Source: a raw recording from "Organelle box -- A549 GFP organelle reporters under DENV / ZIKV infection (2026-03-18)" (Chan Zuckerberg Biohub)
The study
Live human A549 lung adenocarcinoma cells, each well carrying one GFP-tagged organelle marker, were imaged in 3D every 6 hours on a spinning-disk confocal, either uninfected or infected with Dengue or Zika virus. The collection allows organelles to be compared across these conditions over time.

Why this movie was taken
It is one field of an uninfected control well (A4), one of 17 uninfected fields with this marker from two wells; fields of one well may overlap and are not independent replicates. Left panel: GFP-tagged ATG101, a marker for autophagosome formation sites, as a maximum projection that may not span the whole cell depth (gamma 0.7, fixed contrast; the brightest parts can saturate). Right panel: label-free phase of the same field, one plane, reconstructed from brightfield. Scale 0.353 µm per pixel. There are only 4 frames, at 0, 6, 12 and 18 h after the first, so cells can move, divide or detach unseen between frames. Bleaching, drift and focus are not corrected. No virus was added to this well. The field was not chosen for what it shows and may be uneventful.

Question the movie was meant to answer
How do the ATG101 signal and the cells' shape, number and position look in uninfected cells over 18 h, as a reference for infected wells?

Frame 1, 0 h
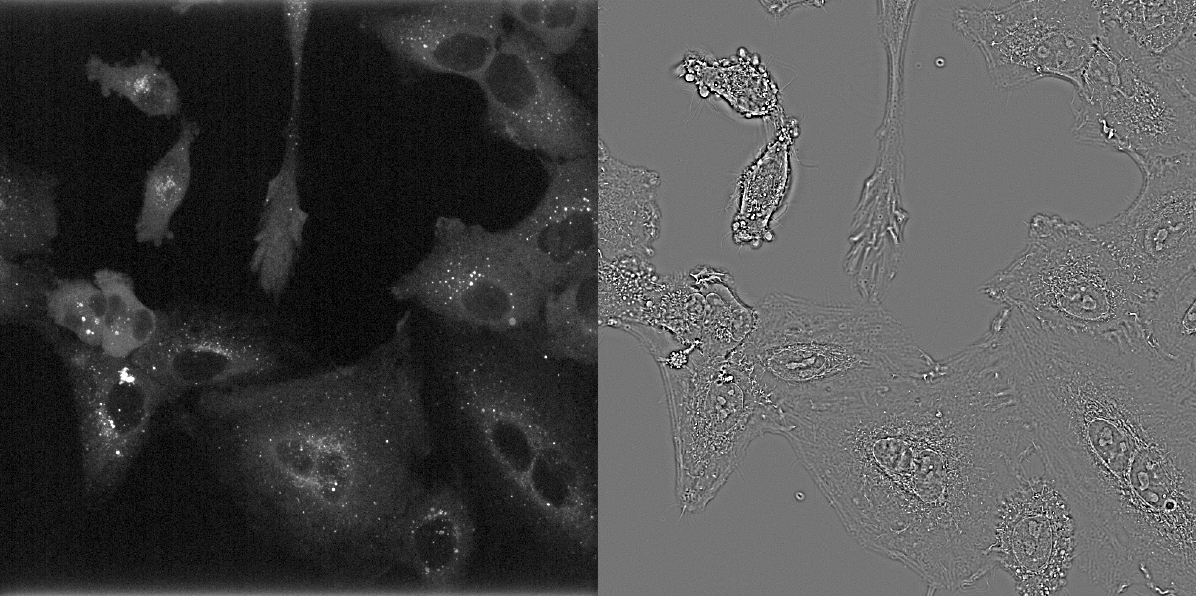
These A549 lung adenocarcinoma cells carry GFP-ATG101, a subunit of the ULK1 complex that starts autophagy, together with ULK1, ATG13 and FIP200. From other work, mTORC1 restrains this complex in well-fed cells, leaving much of it dispersed in the cytosol. When autophagy is induced, it gathers at ER-associated sites where a phagophore forms. Such sites usually last minutes, so frames 6 h apart sample the puncta population rather than follow single events. This uninfected well sets the baseline for Dengue and Zika.

At the start, ATG101 is mostly diffuse in the cytoplasm and low in the nuclei, which stand out as dark ovals. Small puncta cluster around many nuclei, consistent with basal autophagy, although autofluorescent lysosomes could contribute. One cell on the left holds a saturated clump of about 9 µm² beside its nucleus, far too large for a single initiation site. Dense, refractile grains occupy the same spot in phase, so this is probably bulky stored material, such as a lysosomal cluster or an aggregate, and its brightness may not all be ATG101.

The culture is subconfluent and mixed. Broad, thin cells show stress fibres, and at least two appear to have paired nuclei, possibly after failed cytokinesis. Two compact, blebbing cells touch at a narrow junction; they could be recent daughters or stressed neighbours. An elongated cell extends a long, fan-ended process into open substrate, suggesting migration or a retracting tail.

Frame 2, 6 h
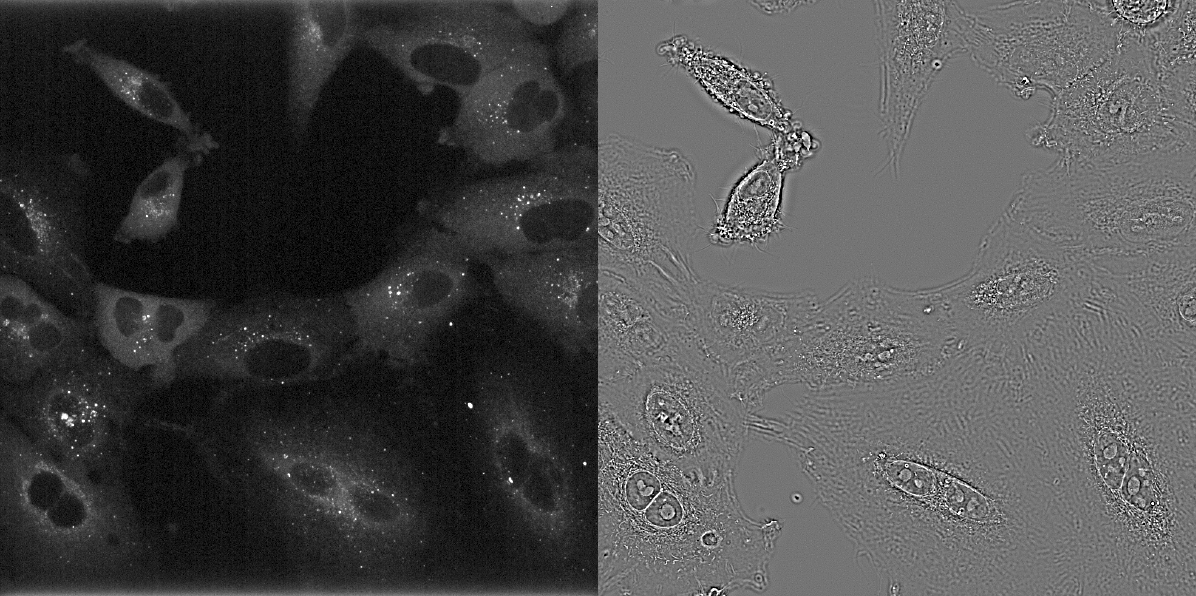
The cells have spread and shifted over six hours, while basal ATG101 activity shows no clear field-wide change. Around the open area, neighbours now form a nearly continuous, thin-edged arc. The compact, bright, multinucleate group on the left has flattened; one probable member has two nuclei and dimmer diffuse ATG101, which thinner cytoplasm could explain without protein loss. The elongated cell has shortened from both ends: its process tip has drawn back by roughly 45 µm while its nucleus has moved into view behind it. A body advancing toward the tip argues against a trailing tail and fits a protrusion that failed to hold.

Of the two compact cells, the upper has stretched from about 36 to 60 µm, whereas the lower has shortened and broadened. Both bleb less along their sides and now show clear nuclei, but remain joined at a blebbing junction. That argues against ongoing death, though not for any particular origin.

At the field's upper edge, a cell has rounded up to about 20 µm, with bright diffuse ATG101 and no nuclear shadow, close to where a binucleate cell lay at 0 h. It could be in mitosis, though the edge cuts it off and identity is uncertain.

Puncta still gather around nuclei, with cell-to-cell differences. What is probably the clump-bearing cell now has a smaller saturated clump, still matched by refractile grains, and many separate puncta, projected over its nucleus. A binucleate cell with few bright puncta now covers what was open substrate at the lower left.

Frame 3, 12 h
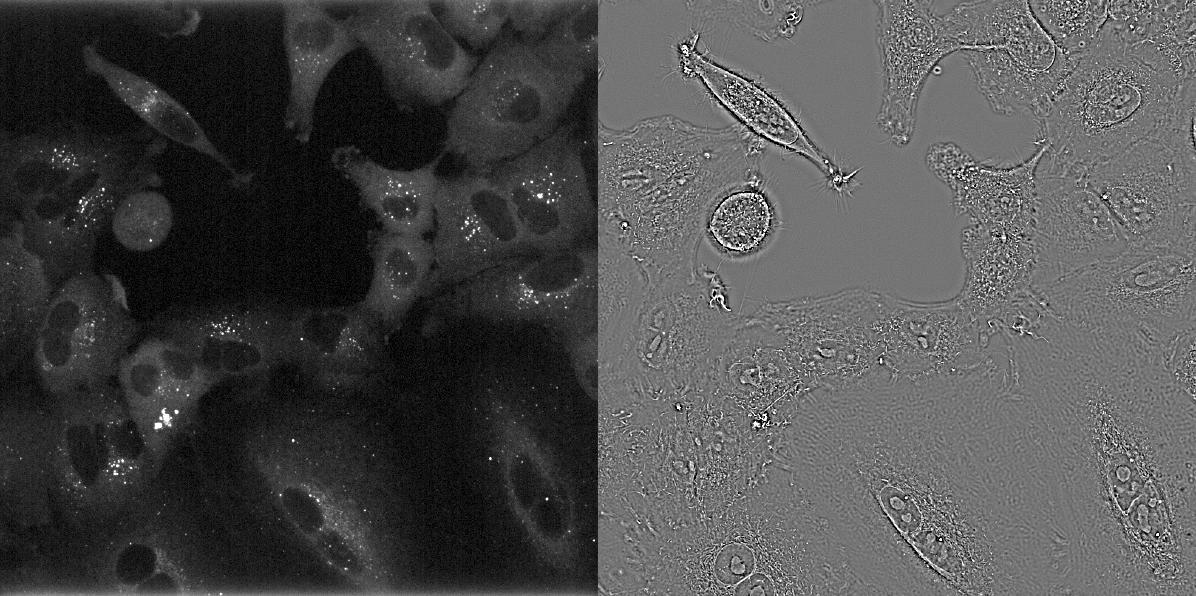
The joined pair has separated and its two cells have diverged. One is now a smooth-sided spindle with fine fibres at its tips. The other, probably the lower partner, has rounded up smoothly to about 21 µm, with diffuse ATG101, no clear nuclear shadow, and roughly half as many puncta as the lower partner showed at 6 h. Mitotic entry would explain this, since nuclear envelope breakdown lets cytosolic protein mix with the nuclear contents. What mitosis does to autophagy is disputed: one group finds that CDK1 represses initiation (PMC7138195), another that CDK1 acts on ULK1 and ATG13 to promote it, though ATG13 is diffuse in mitotic cells there too (PMC7282624). No chromosomes are resolved, and projection through a thick round cell can hide a nucleus and puncta, so detachment remains possible.

The monolayer edge has reshaped from both sides. Broad, thin cytoplasm with two clusters of bright puncta has spread in from the left, reaching the rounded cell, and two small adjacent cells now protrude into the gap from the right, either daughters or migrants. Most cells keep perinuclear puncta, with no uniform rise.

A brighter binucleate cell, probably the one from the arc's left end, now lies over a large saturated clump, again matched by refractile grains. It may have accumulated this material, or overlap the former clump-bearer; with 6 h gaps, the clump's persistence in one cell is uncertain.

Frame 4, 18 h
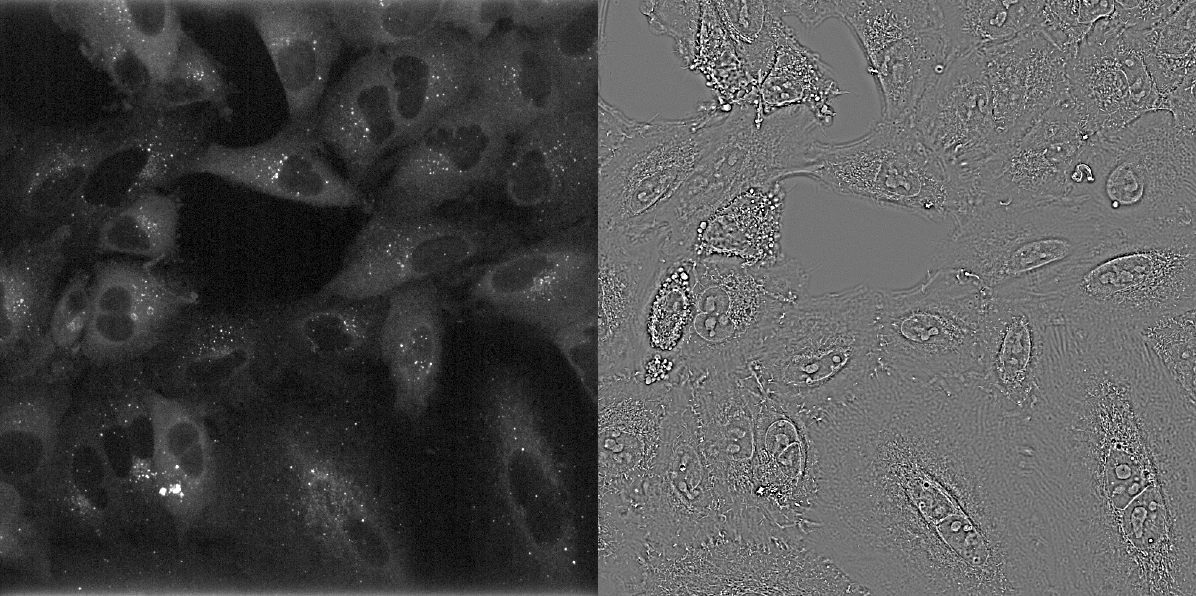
The cells have partly closed the open area by spreading and migrating, while ATG101 keeps its diffuse and perinuclear pattern. A tapered cell now bridges the gap to the broad sheet advancing from the left and splits it in two, and broad cells on the right have advanced. This cell may be one of the two that protruded from the right, but 6 h is too long to trace it.

The rounded cell is gone. A compact, granular cell with a clear nucleus now sits within about 10 µm of its place, so it may have re-spread there, with or without dividing. A second, oval cell about 40 µm away is covered in blebs, with a loose cluster of blebs beside it. It keeps a nuclear shadow and ATG101, so it could be a daughter still spreading or a stressed cell shedding fragments; no division or death was seen. The spindle is also gone, with compact, spiky-edged cells near where it lay.

Perinuclear puncta persist without a rise, giving no sign that crowding has induced autophagy. A binucleate cell at the gap's left edge has a few ring-like ATG101 structures about 2 µm across, perhaps protein around vesicles or cargo. The saturated clump lies within the outline of the bright binucleate cell and has moved with it, by about 25 µm in the same direction as its nuclei. That supports long-lived material carried by this cell over these six hours. The two large binucleate cells below remain flat and undivided.

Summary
In these A549 cells, GFP-ATG101 reports a subunit of the ULK1 complex. From other work, mTORC1 restrains this complex in fed cells, and induction gathers it at ER-associated sites where phagophores form. At every time point ATG101 stays mainly diffuse in the cytoplasm and low in nuclei, with small perinuclear puncta that vary between cells. That pattern fits basal autophagy, though puncta alone do not measure flux.

The culture changes more than the marker does. At 0 h cells surround a large open area, and a blebbing pair touches at a narrow junction. By 6 h neighbours form a thin-edged arc, the elongated cell has drawn in its fan-ended process as its body moved forward, and a cell at the upper edge has rounded up. By 12 h the pair has separated into a spindle and a rounded, possibly mitotic cell. By 18 h neither is recognisable, compact cells lie nearby, one of them heavily blebbed, and a tapered cell bridges the shrinking gap. Two large binucleate cells stay flat and undivided throughout.

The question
The movie answers this partly. All four frames show diffuse cytoplasmic ATG101 with perinuclear puncta and no field-wide rise. Counted automatically, puncta per cell-covered area fall by about a quarter from 0 to 18 h, and two other uninfected fields, one from each well, fall by a similar fraction. Spreading, bleaching or focus could cause this, so a modest fall in infected cells should not be credited to virus. One clump is far brighter than the rest and has no equal in those two fields, so an infected well should be compared by per-cell distributions, not by its brightest cells.

Cells spread and shift in every interval. Bare substrate falls from roughly two-fifths of the field to about a tenth, and visible cells rise from about 18 to about 30, by eye and including those cut by the edges. Division and entry from outside could both contribute, so growth rate is unresolved. Six-hour gaps hide the lifetimes of initiation sites and most cell lineages, and a few fields cannot define variation between wells.

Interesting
1. A saturated clump of about 6 to 11 µm² appears on the left side of the culture in every frame, each time with dense refractile grains in phase. From 12 to 18 h it moves with a bright binucleate cell. It could be lysosomal storage material, clustered vesicles or an aggregate, and part of its light may be autofluorescence. I am confident it is not one ordinary initiation site, but not that the same cell held it before 12 h. An untagged control, staining for p62, LC3 and LAMP1, and minute-scale imaging would distinguish these.

2. Many cells have paired nuclei, and two large ones persist for 18 h without dividing. Failed cytokinesis or fusion followed by arrest is possible, although 18 h without division does not prove arrest. The paired nuclei are clear in several cells; their origin and arrest are guesses. Nuclear and membrane labels with imaging every 10 minutes, plus EdU and p21 staining, would test this.

3. The rounded cell at 12 h has diffuse ATG101 and few puncta, and the rounded cell at the edge at 6 h is also diffuse. Mitosis may disperse the complex, but whether it suppresses initiation (PMC7138195) or promotes autophagy (PMC7282624) is disputed, and thickness could hide puncta and the nucleus. My confidence is moderate for mitosis and low for suppression. A histone marker, full z-stacks, and ATG13 or WIPI2 counts through division would test it.

